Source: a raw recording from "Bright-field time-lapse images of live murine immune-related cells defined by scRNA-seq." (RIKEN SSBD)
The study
The depositors filmed single live mouse cells, then isolated each with an automated cell picker and profiled it by single-cell RNA sequencing, which gave its type. One set covers three cell lines (T cell, leukemia, hematopoietic progenitor); the other covers primary blood CD4+ T, CD8+ T and B cells.

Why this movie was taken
It is one of many recordings pairing a live cell's appearance with a sequencing-based identity. This cell was assigned to the leukemia line; the three lines were apparently imaged as a mixture (inferred from the file name). Greyscale bright field, one focal plane, Nikon Ti2-E inverted microscope, 20x objective. There is no fluorescent marker; brightness is optical contrast and depends on focus. 30 frames, 1 min apart, 0 to 29 min. The field is 32 x 32 µm, enlarged 4x (bicubic) to 0.08 µm per pixel, with fixed linear contrast and no frames dropped or averaged. The crop appears re-centred on the cell in each frame (inferred), so travel cannot be measured, and neighbours or debris may shift with the crop. No treatment, stimulus or control is recorded; medium, temperature and substrate are unknown. It was not chosen for any event.

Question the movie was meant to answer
What do the shape, outline and internal texture of this cell look like over 29 min, and do they change?

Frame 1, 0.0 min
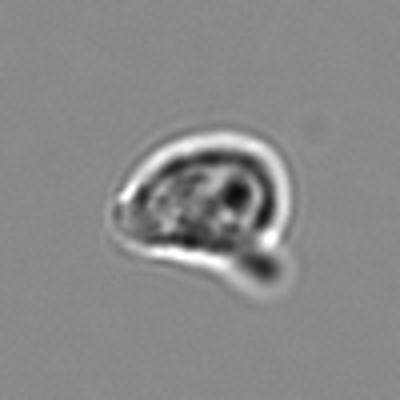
This is a single living mouse leukemia-line cell, its identity assigned afterwards by sequencing. Such a blood-derived cell packs a large nucleus into a thin layer of cytoplasm, bounded by a membrane resting on an actin-myosin cortex. In leukocytes generally, even cortical tension rounds the cell, while local actin polymerisation pushes out protrusions and myosin contraction squeezes the body or pinches off a rear uropod. The recording asks how stable that shape and the internal texture are over half an hour without a recorded stimulus.

At the start the cell is not resting as a sphere. Its body, roughly 14 µm long, is domed on one side and flattened to slightly concave on the other, so cortical forces or adhesion must be uneven around it. At one corner a knob a few micrometres wide joins the body through a narrowed neck; it could be a uropod or a bleb, and one frame cannot separate them. The opposite end tapers into a paler, probably thinner margin, which might be a leading edge, though direction of travel is unknown. The sharp, continuous outline suggests an intact membrane. Inside, the cytoplasm and nucleus make a mottled texture with one prominent dark body, possibly a vacuole, lipid droplet or nucleolus; unlabelled contrast cannot say which.

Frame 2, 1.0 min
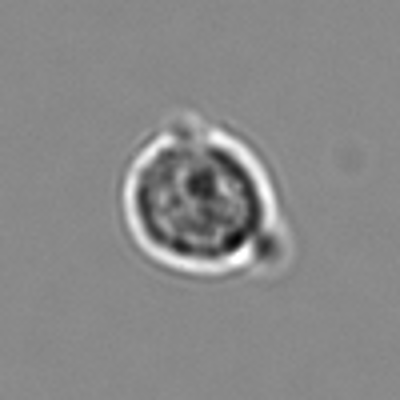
The cell moves and rounds up within a minute. Against the faint, fixed background it travels about 4.6 µm toward its tapered end, and its body shortens from about 14 µm to nearly circular, 11-12 µm across. The advancing body now covers the place where the pale tapered margin lay, so cytoplasm probably filled that margin instead of the cell withdrawing it. The knob's tip is brought forward by about 5 µm, so the rounding comes partly from the rear catching up, probably through actomyosin tension in the cortex. A rolling cell seen from a new angle could also look rounder, and some passive drift cannot be excluded.

The knob persists, is smaller, and lies behind the movement, which favours a uropod-like rear over a short-lived bleb. A small, pale protrusion a few micrometres wide now interrupts the outline well to one side of the old margin. The cell may have started a new site of protrusion, either by local actin polymerisation or by blebbing through a weak patch of cortex. The dark body looks more central and less compact, through internal displacement or a shift in focus.

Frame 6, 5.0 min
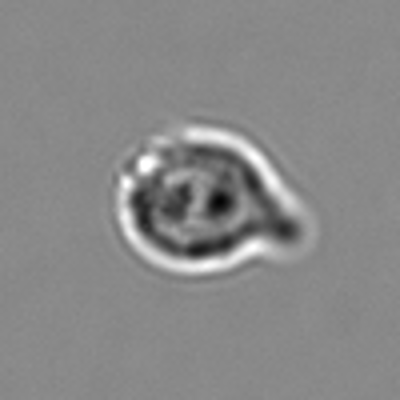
The cell slows while it alternates between extension and rounding, with the knob always behind. It first advances about 3 µm toward the side where the small protrusion stood, then only 1-2 µm per minute. From 2 to 3 min the knob's tip hardly moves (about 0.5 µm) while a ragged, pointed margin is pushed out opposite it, stretching the cell to about 17 µm. By 4 min the cell is round, mainly because the knob comes forward by about 2 µm while the body's front holds its place and fills much of the margin, leaving a small remnant. At 5 min it is a teardrop, with small irregular projections again opposite the knob. Actin-driven ruffling or small blebs could make this margin, with actomyosin contraction probably pulling up the rear.

The knob outlasts every change, and its neck widens into a taper at 5 min. Blebs inflate within tens of seconds and their rebuilt cortex usually retracts them (PMC9337749), so a uropod-like rear is the better reading, and free rolling is less likely.

An inner contour, about 8 µm across at 4 min, may be the nuclear edge, and two dark bodies lie mid-cell at 5 min. At 2-3 min, however, a strong dark body sits against one flank, within about 2 µm of the outline, so nucleolus, granule and vacuole all remain open.

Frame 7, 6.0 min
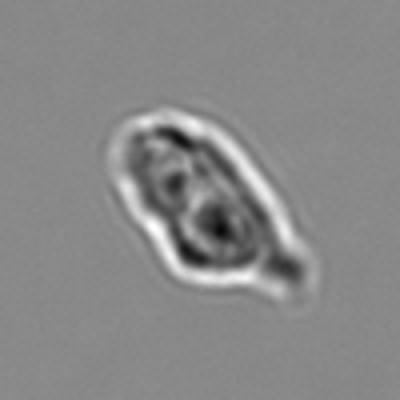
The cell lunges forward: its body advances about 9-10 µm in one minute, after several minutes at 1-2 µm per minute, and it lengthens from about 15 to 18 µm while narrowing to about 9 µm. The front edge gains about 11 µm and the knob's tip follows by about 8 µm, so the cell stretches because its front outruns its rear. Actin-driven advance probably leads, with cortical contraction along the flanks pushing contents forward. The irregular projections at the front have given way to a broad, smooth lobe; they may have merged, or been overrun as the lobe expanded.

One flank is now indented near mid-body, perhaps by locally stronger actomyosin contraction. Such waists are common in amoeboid leukocytes, and this one-sided dent is no evidence of division. The two dark bodies lie further apart, about 5 rather than 3.5 µm, and nearly along the long axis. The nucleus may be stretching, but a rounded contour now surrounds mainly the rear body, so placing both inside one nucleus is insecure.

The knob trails directly behind the movement with its neck distinct again, which strongly supports a uropod.

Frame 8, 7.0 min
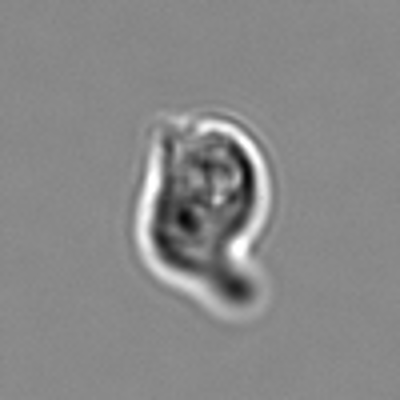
The cell keeps advancing, by about 5 µm, and shortens from about 18 to 15 µm as its rear catches up. The front edge gains about 3-4 µm while the knob's tip gains about 7 µm, so the broad lobe was not withdrawn; the body still occupies its place and reaches beyond it. The cell also bends. Its long axis swings by roughly 25° or more, one flank bulges, and the earlier waist has largely relaxed while a deeper notch appears on the opposite flank, beside the knob. Actomyosin contraction has probably drawn the rear forward and shifted to that side, although a partial roll could also relocate the dent.

At the front, a small, ragged, faint projection breaks the outline, probably thin ruffles or small blebs on the newly advanced edge. The knob is thicker and softer-edged, consistent with cytoplasm pressed rearward or with a tail lifted out of focus; it still trails, as a uropod would.

Inside, only one compact dark body remains clear, and the front half is now coarsely mottled. Rotation or refocusing may hide the second body, so the idea of a stretched nucleus gains no support.

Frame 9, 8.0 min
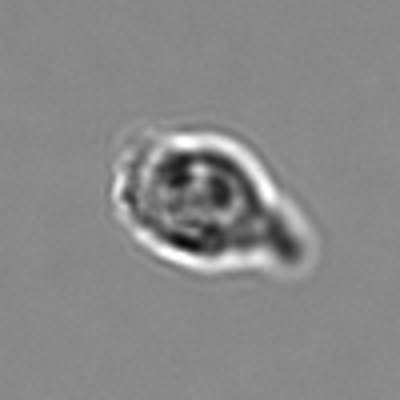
The cell steers. It travels about 6 µm, heading some 60° away from its course of the previous minute, and straightens into a teardrop pointing the new way. Its front-rear axis swings by roughly 45°, and the deep notch beside the knob opens into a smooth taper. The former front end lies over ground the cell has now left, and a new front has advanced to one side of it, while the knob's tip follows by only 3-4 µm. The cell has therefore re-aimed its front and kept its rear, which supports the uropod reading. Relaxation of contraction on the notched flank probably helped it straighten; passive drift could have added to the turn.

The leading side carries a pale, uneven crescent about 2-3 µm deep, separated from the denser body by an inner arc. It may be a thin actin-driven ruffle, or a bleb lifted off cortex left behind as the arc; one frame cannot decide.

Two dark bodies are again visible, about 3.5 µm apart as at 5 min, inside a rounded contour roughly 8 µm across. This keeps nucleoli or dense chromatin possible, with the second body probably hidden at 7 min by orientation or focus.

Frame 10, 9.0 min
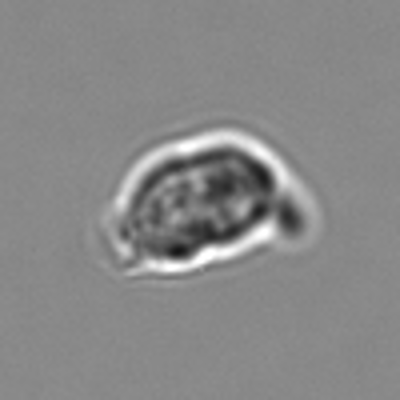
The cell stalls. After crossing about 20 µm in three minutes, body and knob each shift only about 1.5 µm, and the outline stays almost in place while it bends back into a half-dome, so the shape seen at 0 min is a recurring posture. One flank arches while the other flattens, with a shallow dent mid-way, and front tip and knob both curve toward the flat side. Stronger actomyosin contraction along that flank would produce this bend, though a partial roll remains possible.

The pale crescent at the front has gone. A small, faint projection with a thin, pointed edge now sits toward the flattened flank, so the cell has probably withdrawn the crescent and shifted protrusion sideways within its front. Protrusion without net advance suggests the front is not gripping, or that the rear is held. The knob's broad taper tightens into a distinct neck, again fitting a uropod.

Inside, finer mottling and one diffuse dark patch replace the two compact bodies and rounded contour. Their loss resembles 7 min and probably reflects tilt or focus, so it is not evidence of nuclear reorganisation.

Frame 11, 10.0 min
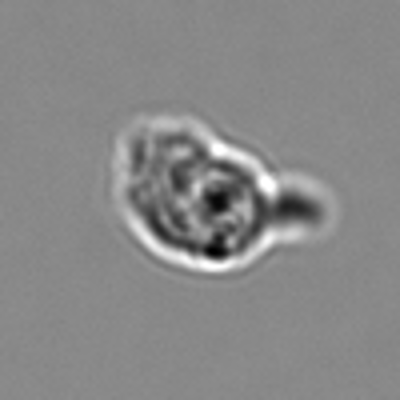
The cell pushes its front out again from a nearly stationary rear, extending from about 16 to 17 µm overall. The body moves about 2 µm forward while the knob's tip shifts only about 1 µm. The flank that was flat now bulges, while the previously arched flank is dented behind the front, so stronger actomyosin contraction has probably switched sides. A roll about the long axis could produce the same mirror-like change.

The pointed projection at the front has gone, and a broad, uneven lobe about 6 µm wide now spreads over new ground toward the opposite flank. Its pale edge and mottled interior suggest a thin, ruffling margin, probably built by actin, though merged blebs remain possible. The front thus keeps its end of the cell but shifts sideways within it.

The knob straightens and lengthens into a blurred stalk about 4-5 µm long, consistent with a uropod stretched as the body moves off from a tip that barely follows; its blur suggests it lies partly out of focus.

A compact dark body reappears inside a rounded contour in the rear half, compatible with a nucleolus or dense chromatin hidden at 9 min. Another dark spot lies against the bulging flank and may be a cytoplasmic granule or membrane fold instead.

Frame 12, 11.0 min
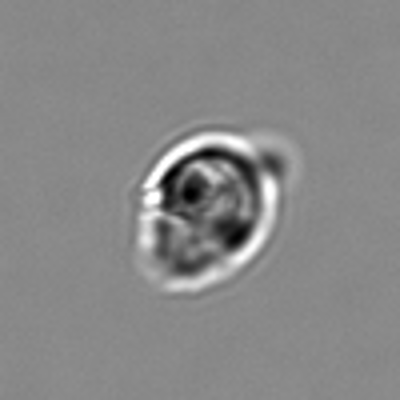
The cell swings its body around its own tail. The knob's tip shifts by less than 1 µm while the body centre moves almost 6 µm sideways and slightly back, and the cell contracts into a compact ovoid, from about 17 to 14 µm overall. The line from knob to body turns by roughly 40°, and the body's long axis by more. The dark spot against the bulging flank stays on that flank, and the indentation stays on the opposite one, so an in-plane swing fits better than a roll about the long axis. The tail is probably tethered to the substrate, directly or by a fine strand. Contraction or a new front could swing the body about it, and passive drift on that tether remains possible.

The ground under the previous broad front lobe is now empty, so here the front really did pull back. The shallow dent behind it has become a sharp cleft, with a fine line running about 2-3 µm inward. Local actomyosin contraction could pinch the membrane there, or the shrinking lobe could fold back against the body. The cleft is one-sided, so it does not indicate division. Ahead of it remains a smaller, paler front lobe.

The stalk shortens to a faint bump of about 2-3 µm, as expected if the body has come back toward the tip. The rounded contour still encloses one compact dark body, compatible with a nucleolus or dense chromatin.

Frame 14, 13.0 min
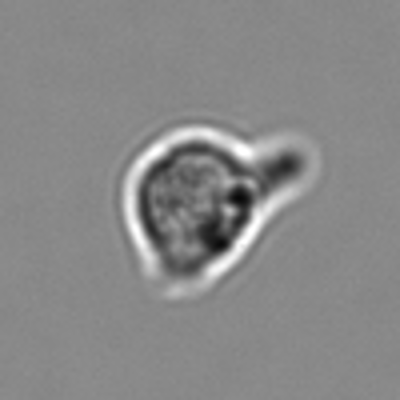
The cell protrudes sideways and then moves its body into the protrusion. At 12 min a pale, ragged sheet spreads about 4-5 µm from beside the cleft, roughly opposite the knob, while body and tail stay put. Its faint, speckled texture suggests a thin actin-driven ruffle, though clustered blebs could look similar. By 13 min the body has shifted about 2.6 µm that way, and a smooth, convex flank covers most of the ground where the sheet lay. Cytoplasm has probably filled much of the sheet, with only its outer edge withdrawn. The cleft was therefore a transient fold or pinch, not a lasting constriction.

As the body moves off, the knob lengthens from about 3 to 5 µm into a stalk, because its tip follows by only about 0.6 µm. This looks like a uropod-like tail being stretched from a held tip, a better fit than one filled by contraction. A pale, tapered margin remains at the front, bent to one side.

Two dark bodies about 4 µm apart now lie along the flank nearest the knob, outside a finely grained area that is probably the nucleus. If they are the earlier pair, which this movie cannot establish, the nucleolus reading weakens and cytoplasmic granules or vacuoles become more likely.

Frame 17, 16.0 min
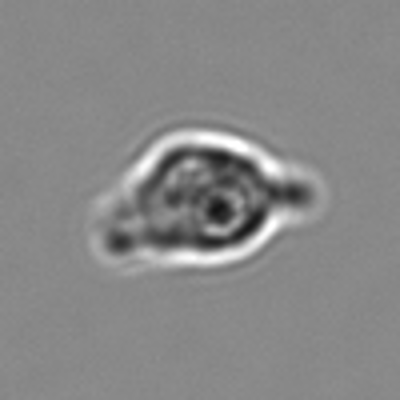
The cell frees its rear and sets off. From 13 to 15 min the body advances about 3 µm per minute and the knob's tip, nearly still from 11 to 13 min, now follows by about 2.6 and then 4 µm; in the next minute the body moves more than 6 µm. Release of a tail contact would explain the change, though no adhesion is imaged.

At 14 min a ragged, speckled margin spreads opposite the knob, probably a thin actin ruffle or clustered blebs. By 15 min the cell has advanced over that ground and is a slightly angular near-sphere, 11-12 µm across, with only a small nick in its outline. It rounds because its tail catches up, not by pulling the front back. By 16 min the front has gained about 9-10 µm and the tail about 6 µm, stretching the cell to about 17-18 µm with a pale front lobe and a small dark tip, perhaps a thicker bleb or folded membrane. Actin growth or pressure at the front and contraction at the rear would produce this sequence.

The knob keeps its narrow neck throughout, again favouring a uropod.

At 14-15 min a dark body presses against the membrane beside that neck; at 16 min one sits further in, ringed by a bright halo. If they are the same, it moved, or the cell tilted. The peripheral position favours a cytoplasmic vacuole, granule or droplet over a nucleolus, though the halo may be partly diffraction.

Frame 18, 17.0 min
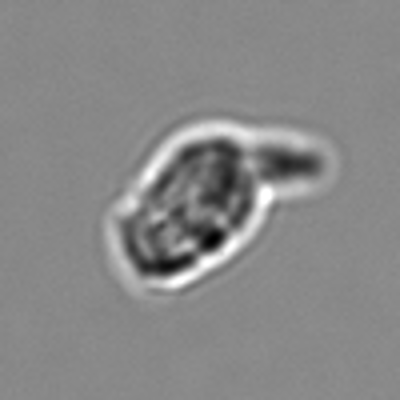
The cell makes its fastest move so far, travelling about 14 µm in one minute and leaving almost all of its previous footprint. T lymphocytes crawling on ICAM-1 average about 13-17 µm per minute (PMC2994845), so this is a plausible crawling speed, although passive drift may add to it. The pale front lobe and its small dark tip give way to a blunt, dense, smooth-edged end, with a small notch on one flank. Because the whole cell has moved past the old lobe, this is a newly placed front; the notch may be a fold where lobe and body met.

The body's long axis swings by about 35°, but the knob keeps nearly the same direction, so the cell bends at the neck. The knob stretches from about 3 to 5-6 µm and broadens. Its tip moved forward by about 12-13 µm, so the tail is being dragged behind the cell and is no longer held in place. Lag behind a fast body, or contraction pressing cytoplasm rearward, could lengthen it; its blur also allows a tail tilted into view. The pale band at its base does not show detachment, because the outline remains continuous.

A dark body now lies against one flank, without its halo. If it is the same one, this further favours a cytoplasmic vacuole, granule or droplet over a nucleolus.

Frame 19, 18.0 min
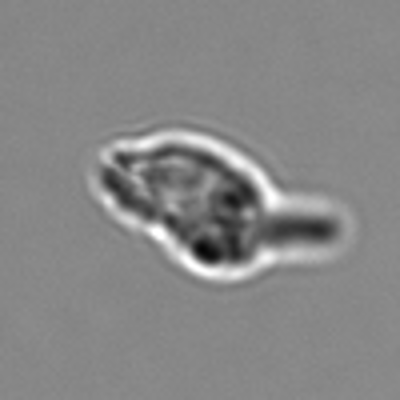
The cell steers while running: it travels about 10 µm, veers by roughly 35-40°, and stretches to about 20 µm, its longest so far. The front gains about 2 µm more than the tail. The body's long axis swings through roughly 80° while the tail turns by less than 10°, so the neck again acts as a hinge. The tail's tip moved forward by about 9 µm, so it is not held; it keeps its direction because it trails along the path the cell has just taken. The blunt end is replaced by a tapered lobe, with a dent at its base on one flank. Since the cell has moved well beyond its former front, the lobe is probably a new leading protrusion on the new heading. Its split tip may be a membrane fold or two adjoining protrusions.

The tail is now an even rod about 6 µm long, and the pale band at its base has largely gone, confirming that it remains attached. Its steady lengthening fits a stretched uropod.

If the dark body on the flank is the same one, it stayed on that flank, which argues against a simple roll. It now sits in the rear bulge with a smaller companion, behind a finely grained area that may be the nucleus. This again favours cytoplasmic granules or vacuoles.

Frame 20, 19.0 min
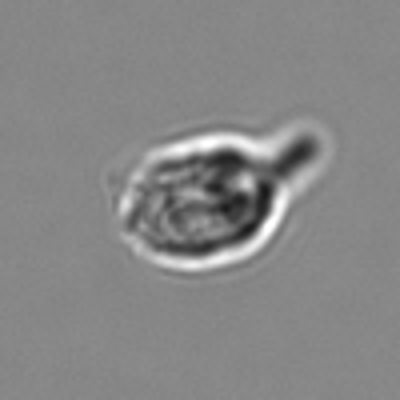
The cell keeps running, about 9 µm in this minute, and plumps up as its tail catches up, from about 20 to 17 µm overall. The tail's tip gains about 10 µm and the front about 7 µm, so the cell shortens from behind. Its heading swings back by about 40°, and the body, now an ovoid roughly 13 by 10 µm, has advanced past the tapered, split lobe instead of simply pulling it in. The new blunt end carries a faint, speckled fringe 1-2 µm deep on the leading side, probably thin ruffles or small blebs. Rear actomyosin contraction is the likeliest cause of the shortening.

The tail shortens from about 6 to 4-5 µm but keeps its neck, fitting a uropod that recoils as stretch eases; tilt could also foreshorten it. It swings 35-40° in the same direction as the body, realigning behind the new course, so it follows the cell's path and is not anchored.

The compact dark body on the flank is no longer distinct. Dark patches now cluster near the tail base, beside a small bright spot, and curved contours fill the mid-body. Organelles may have shifted, but tilt or refocusing could produce the same change, so their identity remains open.

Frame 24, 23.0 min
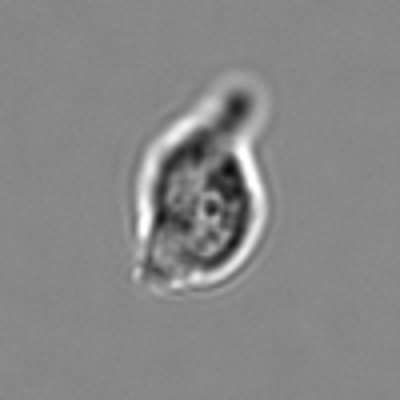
The cell migrates throughout another cycle of rounding and front rebuilding, covering about 35 µm of path in four minutes. By 20 min the speckled fringe has gone and the body is nearly round, 10-11 µm across, with only a small seam opposite the tail. It still advanced about 9 µm in that minute, with the tail gaining about 10 µm and the front about 7 µm, so contraction drew the rear up without stopping the run. The nearly round cell then travels another 10-11 µm by 21 min, when a low bulge appears on the leading side. A ragged cluster of small projections follows at 22 min and a pale, skewed lobe at 23 min, stretching the cell from about 14 to 17 µm. The beaded margin suggests actin ruffling or merging blebs; the fine dark line along one flank may be a membrane fold. Displacement while nearly round could include passive drift, but the tail stays behind the movement.

The tail shortens to about 3 µm, bends sharply at its neck at 22 min, then straightens to about 4 µm. A uropod that survives near-complete rounding suggests rear polarity does not depend on a large front.

A compact dark body with a bright halo reappears mid-body, as at 16 min. Focus varied between frames, so it may have been hidden; vacuole, granule and nucleolus all remain possible.

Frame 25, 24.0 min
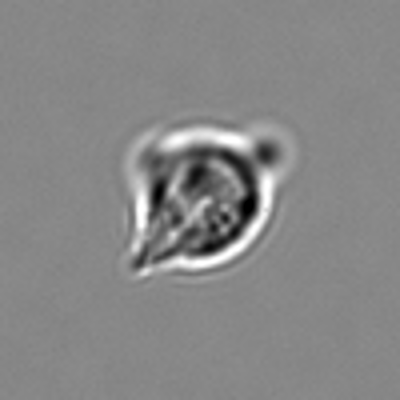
The cell moves on by about 7-8 µm and becomes more compact as its rear gains on its front, while one pointed corner still leads. Overall length drops from about 17.5 to 15 µm, the body becomes nearly circular (about 10 µm across), and the broad, beaded lobe narrows to a point. That point lies about 8 µm beyond the place of the previous front corner, ahead of the old outline, so it advanced with the cell or formed anew; it was not left behind on an adhesion. Fine lines converge on it from inside the cell. They may be membrane creases drawn taut as actomyosin gathers the lobe, or bundled actin.

The tail swings about 35°, bringing it almost opposite the point. It now looks like a round, blurred knob 2-3 µm across, either a uropod drawn in or one tilted out of focus. A second blurred bulge has appeared at the shoulder on the other side of the rear, perhaps a bleb or fold above or below the focal plane.

The haloed body is replaced by two smaller dark spots about 1 µm apart. They lie outside a newly visible curved contour that may be the nuclear edge, slightly favouring cytoplasmic granules or vacuoles.

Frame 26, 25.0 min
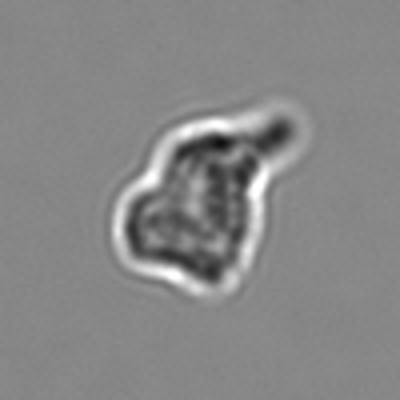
The cell surges forward about 12 µm and re-extends, replacing its pointed front with a blunt one about 10 µm wide and stretching from about 15 to 17 µm overall. The front gains about 2 µm more than the tail. The body now covers the ground where the point lay, so the cell has flowed over that place; nothing shows it was attached there. A rounded lobe and a smaller angular corner form the new front, with a slightly concave margin between them. Actin growth may have started at two sites, or cortical contraction may have pushed cytoplasm into weaker parts of the front. The smooth, dense edge of the lobe looks more like a filled bulge than a thin ruffle.

A notch separates the lobe from the rear body, probably a fold or a local pinch. The blurred shoulder bulge has disappeared, fitting a retracted bleb or a passing fold, though focus also changed.

The tail lengthens to about 3-4 µm in nearly the same direction, again fitting a uropod stretched as the cell extends. Coarse mottling replaces the paired spots and possible nuclear edge, leaving their identities unresolved.

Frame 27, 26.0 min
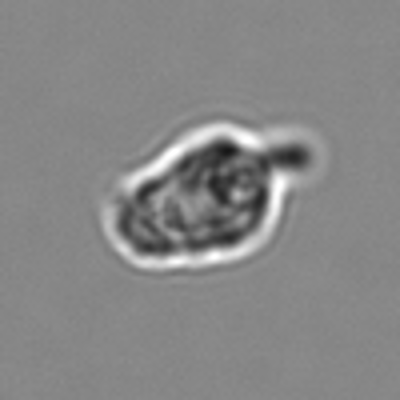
The cell resolves its two-sided front into one and advances about 5-6 µm, half the distance of the previous minute. The rounded lobe seems to have persisted as the single blunt leading end, since the new front adjoins its former place, while the ground under the angular corner is now empty and the flank there is smoothly convex. Cortical actomyosin tension probably drew the corner in and let cytoplasm collect in the lobe. The notch behind the lobe has nearly flattened, so it was a passing fold or pinch. Overall length stays near 17 µm, but the body slims to about 13 by 8-9 µm, with front and tail advancing equally.

Front and tail swing the same way by about 30°, so the cell turns its axis toward the surviving lobe, with passive drift still possible. The tail stays 3-4 µm long with a clear neck, again fitting a uropod.

A ring-like contour about 4 µm across now lies at the tail base, with a thick dark arc and a bright spot. In migrating T cells the microtubule-organising centre sits behind the nucleus (PMC2808253) and endo-lysosomes gather at the uropod (PMC13503823), so a vacuole or organelle cluster is possible. A nuclear fold or a focus change would also fit.

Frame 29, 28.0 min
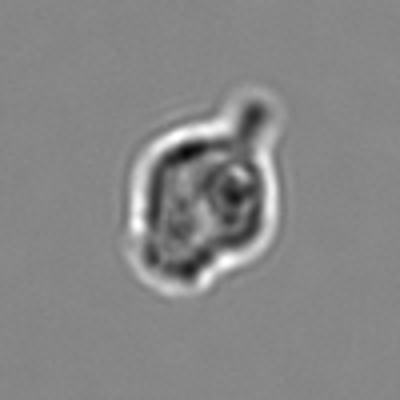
The cell goes through another extension and shortening while travelling about 14 µm and steering. By 27 min it stretches from about 17 to 19 µm, its front gaining about 2 µm more than its tail, and one flank pulls almost straight from front to tail. The neck widens into a taper continuous with the body, as at 5 min, so tension was probably spreading the tail base. By 28 min the tail has caught up, gaining 6 µm against nearly 5 µm at the front; the body has shortened and broadened to about 13 by 11 µm, probably through rear actomyosin contraction, and the neck is distinct again. A stalk about 3 µm long remains, which fits a uropod.

In that last minute the front-rear axis swings about 45°, the tail turns the same way, and the direction of travel turns by about 50°, so this is a change of course. A notch now sets off a blunt front lobe, resembling the fold at 25 min; local contraction or buckling could form it.

A bright spot stays near the tail base throughout, and at 28 min a 4-5 µm contour encloses a dark body beside it, next to a finely grained, possibly nuclear region. This persistence makes a purely focal effect less likely and slightly favours a vacuole or organelle cluster behind the nucleus.

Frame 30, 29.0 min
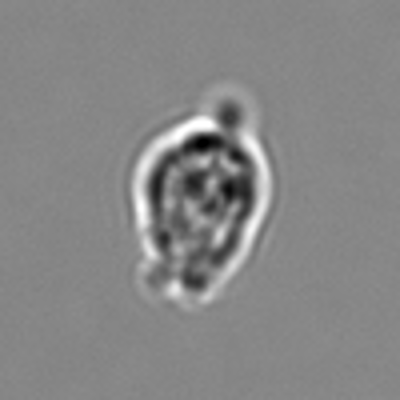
The cell slims into an egg shape, divides its front again and travels about 7 µm more, front and tail advancing about equally, so overall length stays near 17 µm. The body narrows from about 11 to 9-10 µm and the notch beside the blunt lobe smooths out, so it was another passing fold or pinch. A faint, rounded projection about 2 µm across now sits beside a denser tip at the leading end, with a small cleft between them. It resembles a bleb, though a thin ruffle remains possible; flank contraction could have pressed cytoplasm into it.

The tail's stalk becomes a blurred knob about 2 µm across, either a uropod drawn in or one tilted out of focus. A dark body and bright spot persist near its base, but the contour around them breaks into coarse patches, weakening the single-vacuole reading.

Over 29 min the cell ends about 130 µm from its start, repeatedly rebuilding its front while the same tail stays behind. This is durable front-rear polarity in what is probably a crawling cell. Internal texture varies too much with focus and orientation to show lasting reorganisation, and no division is seen.

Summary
This leukemia-line cell travels with one persistent rear and a repeatedly rebuilt front. Measured against the faint fixed background and a debris speck, it ends about 130 µm from its start along a path of about 170 µm. It creeps at 1-3 µm per minute from 1 to 5 min, advances about 20 µm by 8 min, nearly stalls from 8 to 13 min, and runs at about 9 µm per minute from 15 to 29 min, peaking near 14. The narrow-necked knob trails almost throughout and is best read as a uropod. The cell rounds by 1 min, extends to 17-18 µm at 3, 6 and 10 min, is compact at 11 and 15 min, reaches about 20 µm at 18 min, rounds at 20 and 24 min, extends to 19 µm at 27 min and ends near 17 µm. It usually lengthens when its front outruns its tail and shortens when the tail catches up; the front clearly retreats only at 10-11 min. Actin growth or pressure probably drives the front and actomyosin the rear; neither was labelled. During the run, heading follows the cell's own axis through its turns (correlation about 0.85), which favours crawling over passive drift. Drift may still add, since another, roundish cell in this dataset moved about 270 µm in a nearly straight line.

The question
The movie answers the question clearly for shape and outline, and only partly for texture. The cell changes between half-dome (0, 9 min), near-sphere (1, 15, 20 min), teardrop (5, 8 min) and elongated forms (6, 10, 18, 27 min). Its outline stays continuous, smooth along most flanks but often ragged or lobed at the front (3, 12, 22, 23 min), with a tail throughout. The interior stays mottled, with dark bodies, curved contours and finely grained areas that appear and vanish (8, 16, 23, 29 min); dark bodies often lie against the membrane (2-3, 14-15 min), so they are not clearly nucleoli. Tilt and focus could explain those changes, so lasting internal reorganisation is not shown. Three other leukemia-line cells from the dataset stayed nearly round, tailless and almost in place, so this polarised cell should not be taken as typical.

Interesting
The tail survives near-complete rounding (15, 20, 24 min) while the cell keeps moving at 19-21 and 23-25 min, suggesting that rear identity does not depend on a large front. I am confident of its persistence and trailing position, and fairly sure it is a uropod. Labelling ERM proteins, CD44 and myosin, then inhibiting ROCK, would test this.

From 8 to 13 min the tail's tip stays within about 2-3 µm while the body shifts and, at 10-11 min, swings almost 6 µm around it; the run begins after the tip moves again. The tail may have been tethered and then released; confidence is moderate. The tail is also often blurred, and crawling T cells commonly carry a detached, upwardly projecting uropod (PMC2994845), so a fine strand may have held it. Interference reflection imaging with focal stacks, and integrin or calpain inhibition, would test this.

Rounding recurs roughly every 3-7 min, which could reflect pulses of rear contraction followed by renewed protrusion. Confidence in the alternation is high, but in a true rhythm low, because sampling was one per minute. Imaging actin and myosin reporters every few seconds, with blebbistatin or Arp2/3 inhibition, would test for pulses and separate ruffles from blebs.

